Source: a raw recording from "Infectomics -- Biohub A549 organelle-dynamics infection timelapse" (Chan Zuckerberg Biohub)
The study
Live A549 human lung adenocarcinoma cells carrying fluorescent reporters were imaged in 3D over time on the Mantis label-free and light-sheet microscope in three conditions: uninfected, Dengue virus (MOI 5) and Zika virus (MOI 5), with 81 fields each.

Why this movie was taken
It is one of the uninfected control fields (well B2; no virus or vehicle added), a baseline for the infected wells. It was not chosen for what it shows and may be uneventful. Left panel: fluorescence, green = CAAX-mScarlet (plasma membrane), magenta = H2B-IFP (nucleus). Right panel: label-free phase of the same field, one plane. 0.260 µm per pixel; 11 frames, 120 min apart, from 5 h to 25 h after the other wells were infected (taking the archive's 'hours post perturbation' as the first frame). Fluorescence is a projection that may not span the cells' whole depth, reduced in size, with gamma 0.7 and fixed contrast; the brightest parts can saturate. Bleaching, drift and focus are not corrected. No channel reports infection. Fields of one well may overlap, so they are not independent replicates.

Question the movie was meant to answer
How do the shape, position, number, membrane and nuclei of uninfected cells behave over these 20 h, for comparison with the infected wells?

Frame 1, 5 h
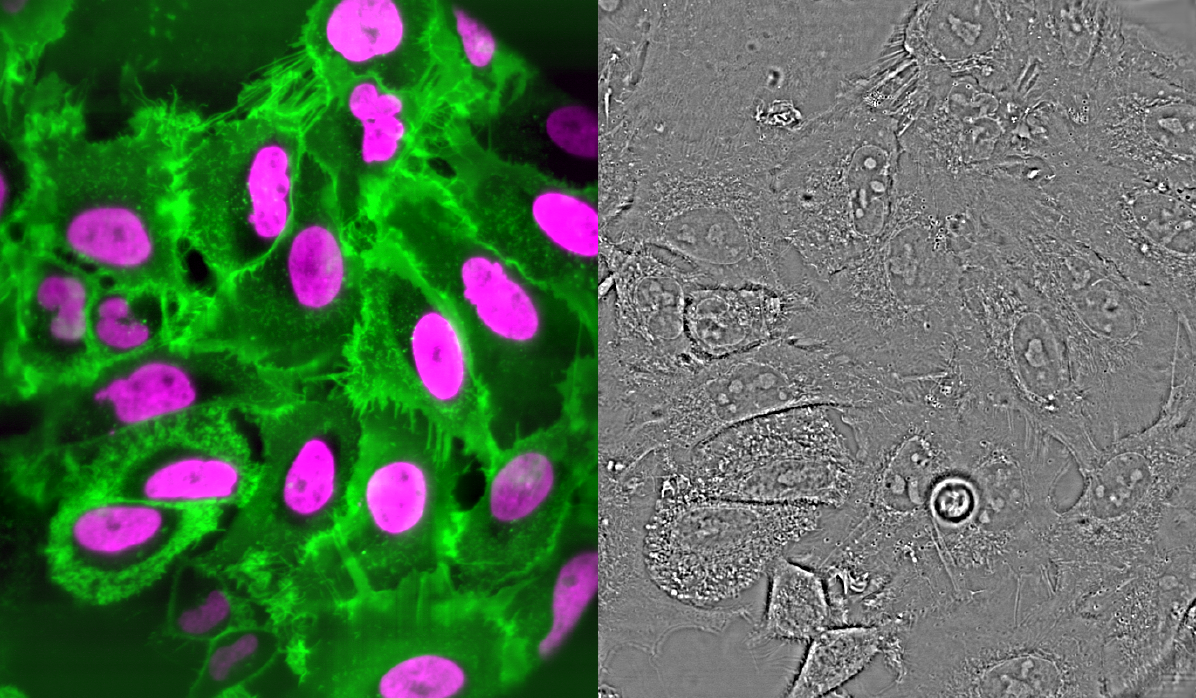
These A549 cells form an adherent epithelial-derived sheet in which each cell grips the substrate, extends and retracts its edges, and periodically rounds up to divide. CAAX-mScarlet is anchored by a lipid tail in the plasma membrane, with some on internal membranes, so it reports cell outlines and protrusions; H2B-IFP is built into chromatin and reports nuclear shape, division and condensation. Without virus, this field shows how much change comes from ordinary growth, crowding and imaging, against which Dengue or Zika damage can be judged.

At 5 h most cells are flat, well spread and nearly confluent, with some bare substrate at the sheet's edge. CAAX is strongest where neighbours meet or overlap, and bundles of fine spikes there are probably filopodia or retraction fibres. Most nuclei are smooth ovals with nucleoli dense in phase and matched by gaps in H2B, as expected of interphase, and I see no clear mitotic figure.

The population is already varied: one nucleus is deeply lobed, two adjoining cells are packed with granules and punctate CAAX, and a few compact cells have small, dimmer, indented nuclei. Those last may be stressed, but one frame cannot show it. Infection cannot explain these features here.

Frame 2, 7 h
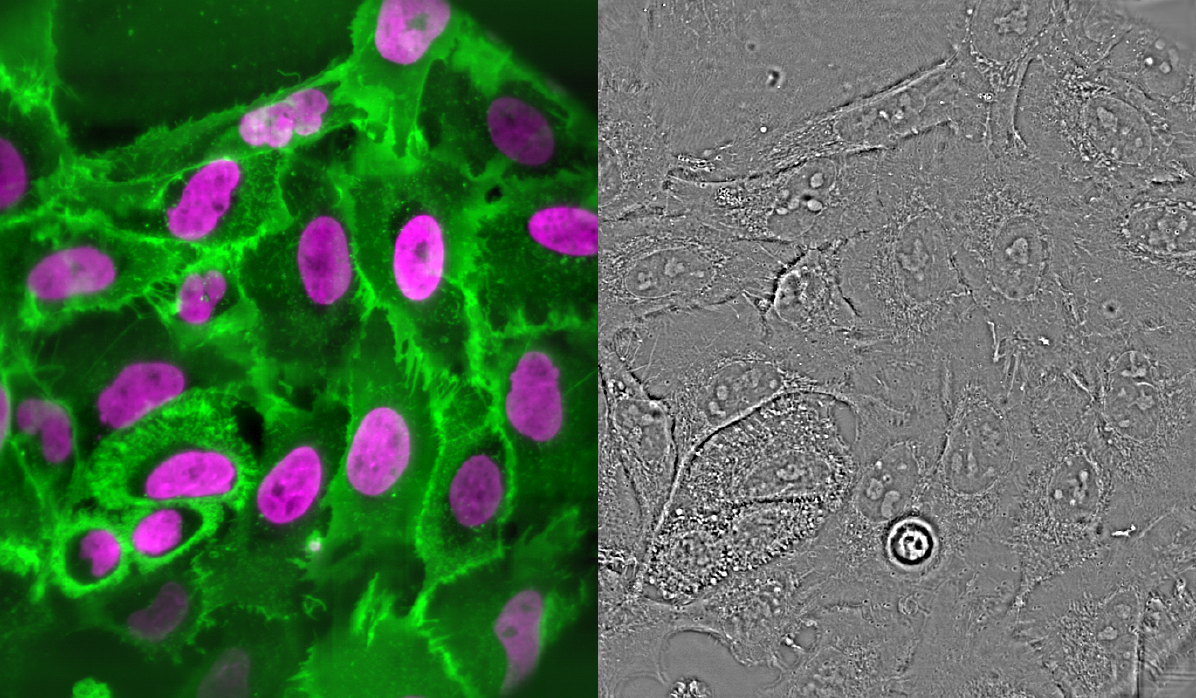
The sheet stays intact while its cells keep crawling and exchanging neighbours, so within two hours motility has redrawn many contacts. CAAX outlines now fill some of the earlier gaps, and the cell with the lobed nucleus has probably stretched along the free margin, where a long, taut edge replaces the bundle of spikes. Its nucleus remains lobed without breaking up, so that shape is at least stable and not early apoptosis.

The lower granular cell has probably divided: two smaller nuclei with CAAX between them lie where one large oval nucleus was. Mitosis fell between frames, so a neighbour moving in remains possible.

The compact cells with dim nuclei below them have flattened and lost their sharp phase edges. That weakens my earlier suggestion of stress; they may have been respreading, perhaps after division.

H2B is dimmer in many nuclei, but without condensation, so bleaching or focus could explain it.

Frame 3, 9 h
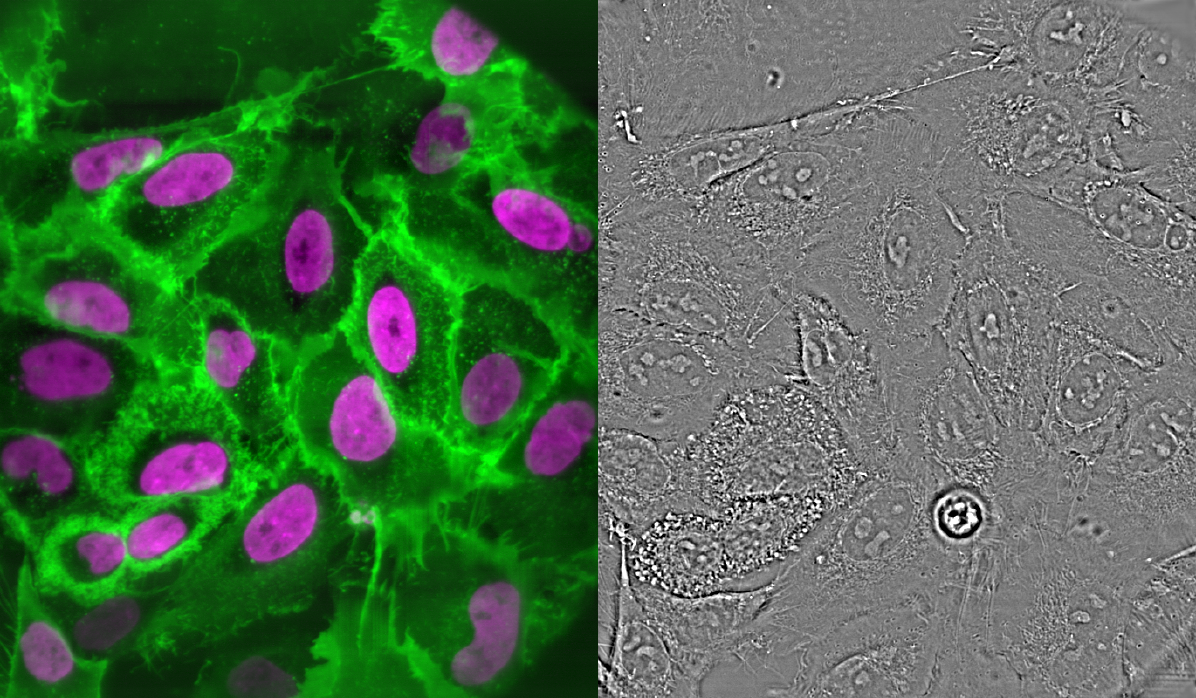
Traction and contractility keep remodelling the sheet. The margin cell has probably crawled along the free edge, drawing its side nearest the upper cluster into a thin CAAX thread, a likely retraction fibre from adhesions that released late. If the nucleus now farther along that edge is its own, the lobes have largely smoothed out. My earlier reading of a stable lobed shape was then too strong, and changing mechanical load on the envelope could explain it.

In the sheet's centre, the cell with the brightest H2B has shifted toward its lower neighbour and drawn in its spread area. Its CAAX rim is now more continuous, consistent with a thicker cell under tighter neighbour contact. Its smooth nucleus keeps a nucleolar gap, so this is not mitotic rounding.

The paired small nuclei have closed up until they touch, with only a thin CAAX line where a wedge separated them at 7 h. Sisters that have not finished separating fit this better than two independent cells. Below the centre, a round, phase-dense body about 12 µm across encloses two compact H2B-positive spheres with CAAX beside them. It is probably a dead A549 cell with condensed chromatin, so some death precedes or accompanies this uninfected culture's growth.

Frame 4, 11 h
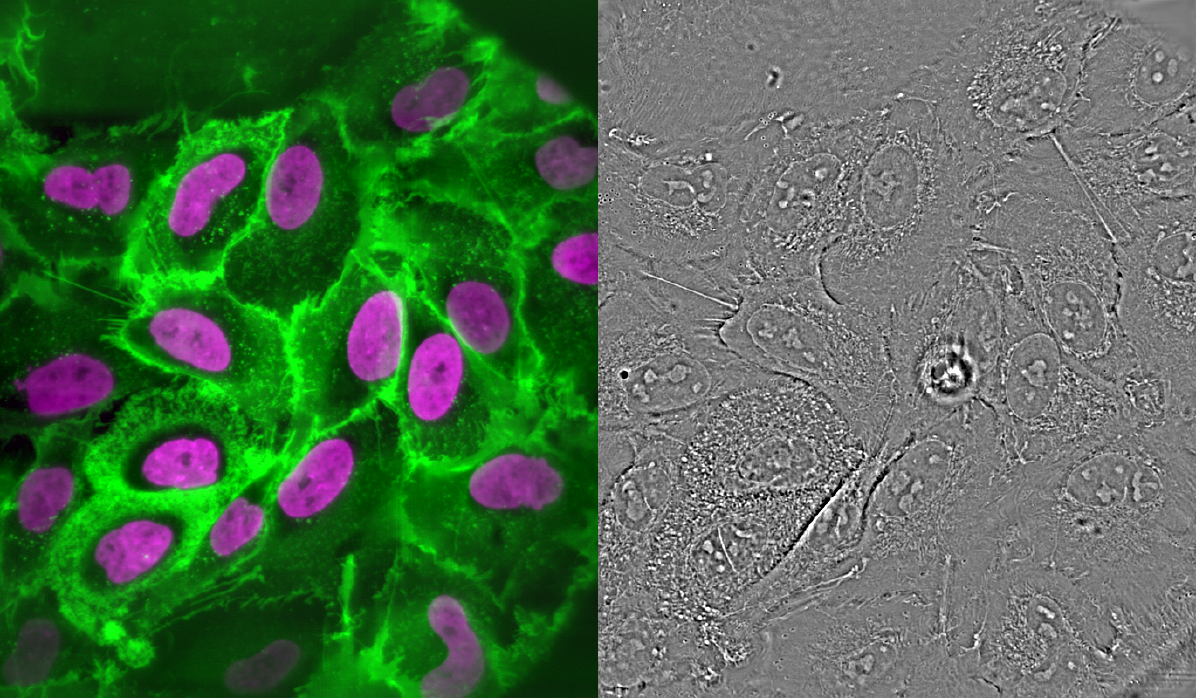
The cells are sliding past one another while their contacts hold, which suggests junctions that turn over without opening the sheet. In the centre, the cell with the brightest H2B has moved down beside its former lower neighbour, which moved up about 20 µm, and a continuous CAAX border still separates them. The dense body, probably a corpse, now lies over the cell that moved up. Along the free margin, the long taut process is gone. Probably its far attachment released and actomyosin tension pulled it back. The nucleus most likely to belong to that cell is now deeply bilobed, which fits reversible deformation.

The lower granular cell's two nuclei now lie together in one continuous CAAX outline, and a sharp phase line crosses the combined nucleus where they would meet. Their total H2B is about what the separate pair held at 9 h, so neither has left. The cleavage furrow has probably regressed, leaving the cell binucleate. The slender, less granular cell along its flank is therefore more likely the compact cell with the notched nucleus, squeezed into a gap, than a departing sister. Intact nuclei argue against widespread death, and I see no mitotic figure.

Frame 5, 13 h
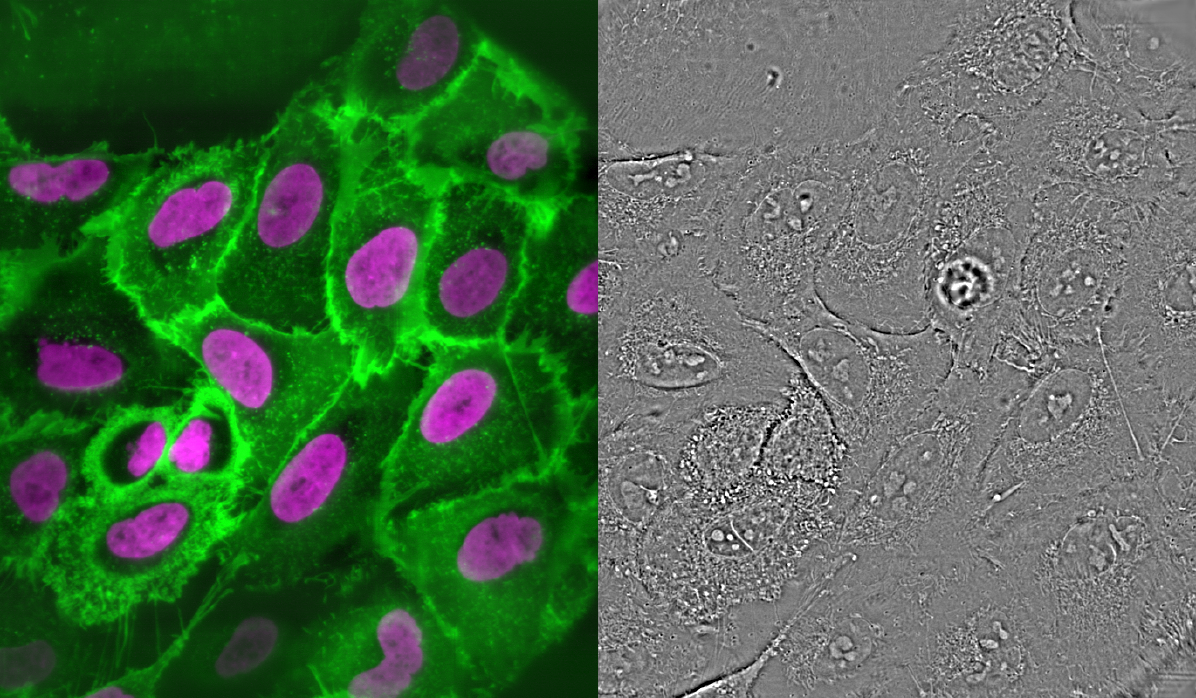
The upper granular cell has most likely divided since 11 h. Its single large nucleus has been replaced by two small, bright, irregular nuclei facing each other across a CAAX-rich border, and phase shows a deep cleft between two equally granular cell bodies. Their combined H2B is close to that of the single nucleus they replaced. Compact chromatin and a new partition fit daughters in late telophase or early G1, after the actomyosin ring has closed; whether abscission is complete cannot be seen. The slender neighbour is a less likely source, as it was less granular and has probably slid down toward the lower edge, where an elongated cell now lies.

In the centre, the two cells that were pressed together have parted, and the brighter-H2B cell has respread. A neighbour occupies the space between them, so contacts exchanged without opening the sheet. The cell that moved up keeps climbing with the dense body over it, which suggests the body is attached or already engulfed.

The lower granular cell's nucleus is a smoother oval in H2B but is still crossed by the phase line seen at 11 h, so two abutting nuclei remain more likely than one nucleus that regained its shape.

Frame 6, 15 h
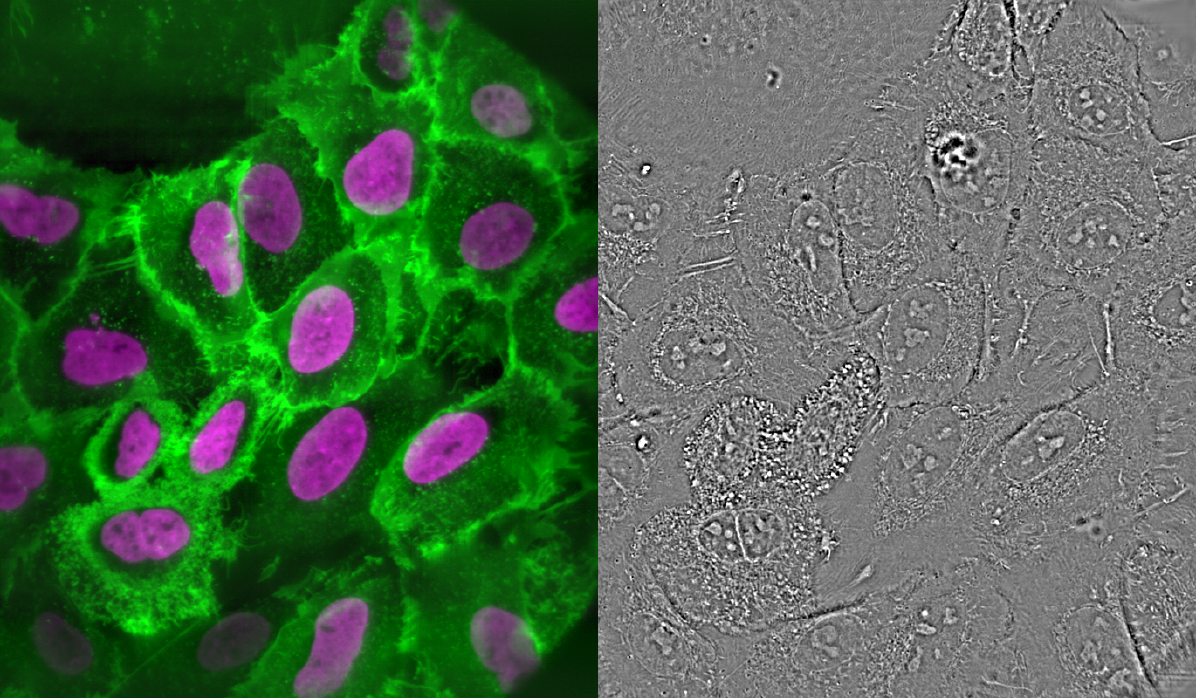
The two daughters of the upper granular cell are respreading as early G1 cells, but a fine H2B thread about 8 µm long still joins their nuclei across the cleft. This is probably a chromatin bridge, so the furrow ingressed before the chromosomes had fully separated; in other human cells such bridges delay abscission and can end in furrow regression (PMC8699595). The nuclei have moved apart and become smoother and less H2B-bright, as expected when chromatin decondenses. One daughter has elongated away from its sister, with CAAX-rich fibres at its leading end; both remain granular, so that trait was inherited. A small nucleus at the sheet's edge trails a similar H2B thread.

The lower granular cell's nucleus is clearly bilobed again, with the persistent phase line through its cleft, which supports two abutting nuclei in one cell.

The cell carrying the dense body has crawled about 25 µm toward the free margin, body and all, behind a CAAX-rich lamella. A different bright-H2B cell has moved about 23 µm from beside the granular cells into the centre, while the originally brightest cell stays below it. One neighbour's nucleus is narrowed and kinked against a border, probably from crowding. A compact margin cell has a dim, constricted nucleus; nothing shows it dying.

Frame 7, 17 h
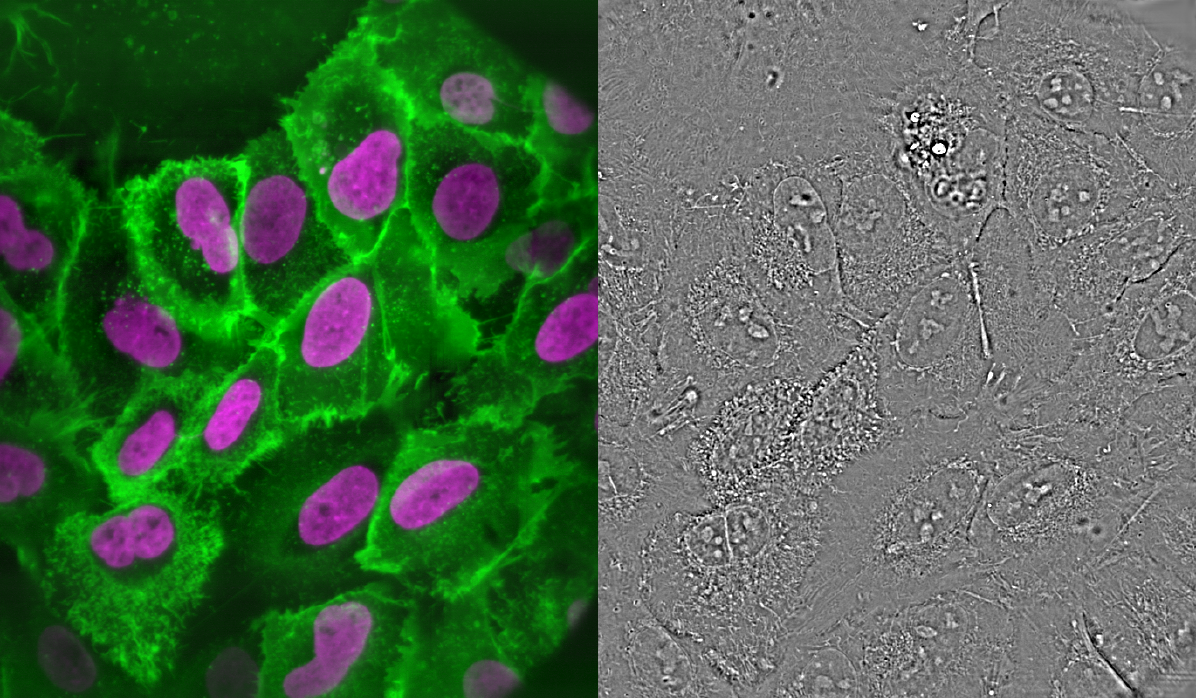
The two daughters of the upper granular cell have progressed further into interphase, yet they remain tied by chromatin. Their nuclei are now smooth, evenly textured ovals and their thick CAAX rims have flattened into a shared spread patch, but the thread between the nuclei carries H2B, so it is a lingering chromatin bridge rather than the border. At the sheet's edge, a second pair of nuclei is joined by a longer H2B thread, so the defect is not confined to one division.

The bright-H2B cell that recently took the centre has extended toward open space below it. Its rounded lower edge is now a broad, spiky CAAX lamella, probably driven by actin protrusion, while straight fibres mark its flank.

In the cell near the free margin, the compact dense body has given way to a cluster of droplets or vacuoles. Several carry H2B-positive specks or CAAX rims, which favours breakdown of an engulfed corpse over simple vacuolation; the cell's own nucleus is indented but not collapsed.

The lower granular cell's cleft persists as its body tapers away from the daughters, supporting binucleation. The compact margin cell is no longer identifiable; migration out of view is as plausible as loss.

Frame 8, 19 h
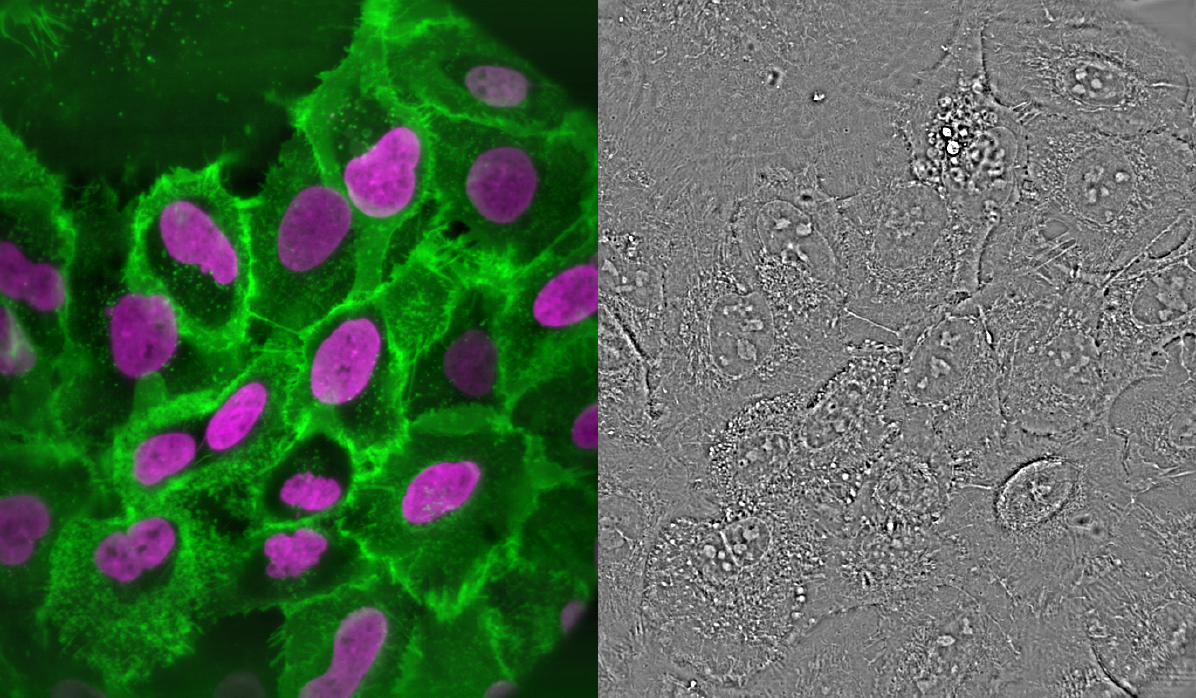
Another cell has divided, giving the clearest evidence yet that this uninfected sheet is proliferating. The large, smooth nucleus below the centre has been replaced by two compact, lumpy nuclei whose irregular sides face each other across a CAAX-rich border. Daughter chromatin is probably decondensing inside re-forming envelopes in late telophase or early G1; a tiny H2B speck between them may be a lagging fragment. Mitosis itself fell between frames, and abscission cannot be judged. Beside the pair, the cell that had the brightest H2B at 5 h has a smaller nuclear profile with a steep phase rim, as if it had thickened.

The bright-H2B cell now in the centre has lost its broad lower lamella and narrowed, with its front pressed against the dividing pair. A dim-nucleus cell has probably migrated in beside it, filling the gap. A taut CAAX thread, also visible in phase, links the central cell to a neighbour and probably remains from a contact stretched as they separated.

The granular daughters' nuclei have been drawn closer, and the H2B thread between them has shortened to about 2 µm, with no clear border left. That suggests their furrow is opening again. The vacuolated cell keeps its droplets and an intact, indented nucleus, arguing against rapid death.

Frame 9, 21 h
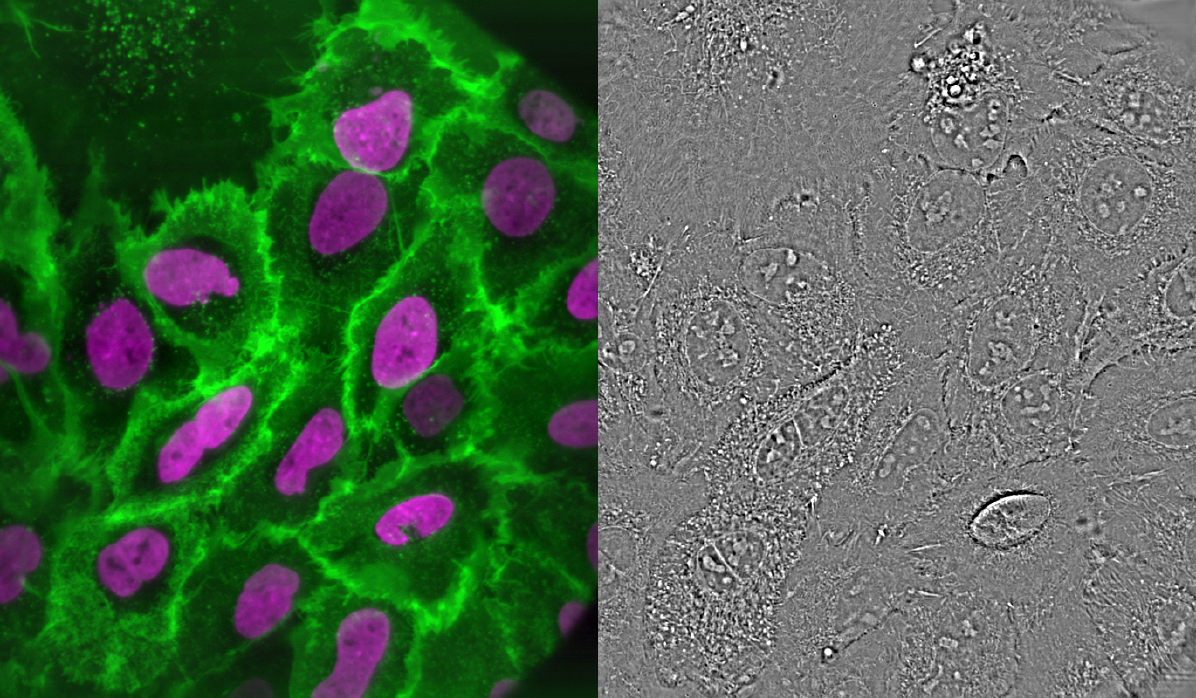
The granular cell that divided near 13 h has become binucleate. Its two nuclei abut inside one continuous CAAX outline with no membrane between them, and a phase line now crosses where they meet, as in its lower granular neighbour. Their chromatin bridge and the deep cleft seen earlier make late furrow regression, after incomplete chromosome separation, the best explanation, though the bridge was not shown to cause it.

The 19 h division is progressing differently. Its nuclei have moved about 40 µm apart and smoothed as chromatin decondenses, consistent with early G1 daughters respreading. The upper one is bent as its cell wedges between neighbours.

The adjacent cell, which had the brightest H2B at 5 h, now has a nuclear profile of about 195 µm² against 290 at 17 h, with a notch and a very steep phase rim. Contraction or tilting of a thickened nucleus could explain this; it has not divided.

The central bright-H2B cell has crawled about 16 µm sideways, and the dim-nucleus cell has slipped against its lower flank. The taut thread has thinned to a faint trace.

At the margin, the droplets have shifted outward from a now less indented nucleus, favouring reversible pressing over degeneration. Another nucleus has a small terminal knob, possibly a bleb, without condensation.

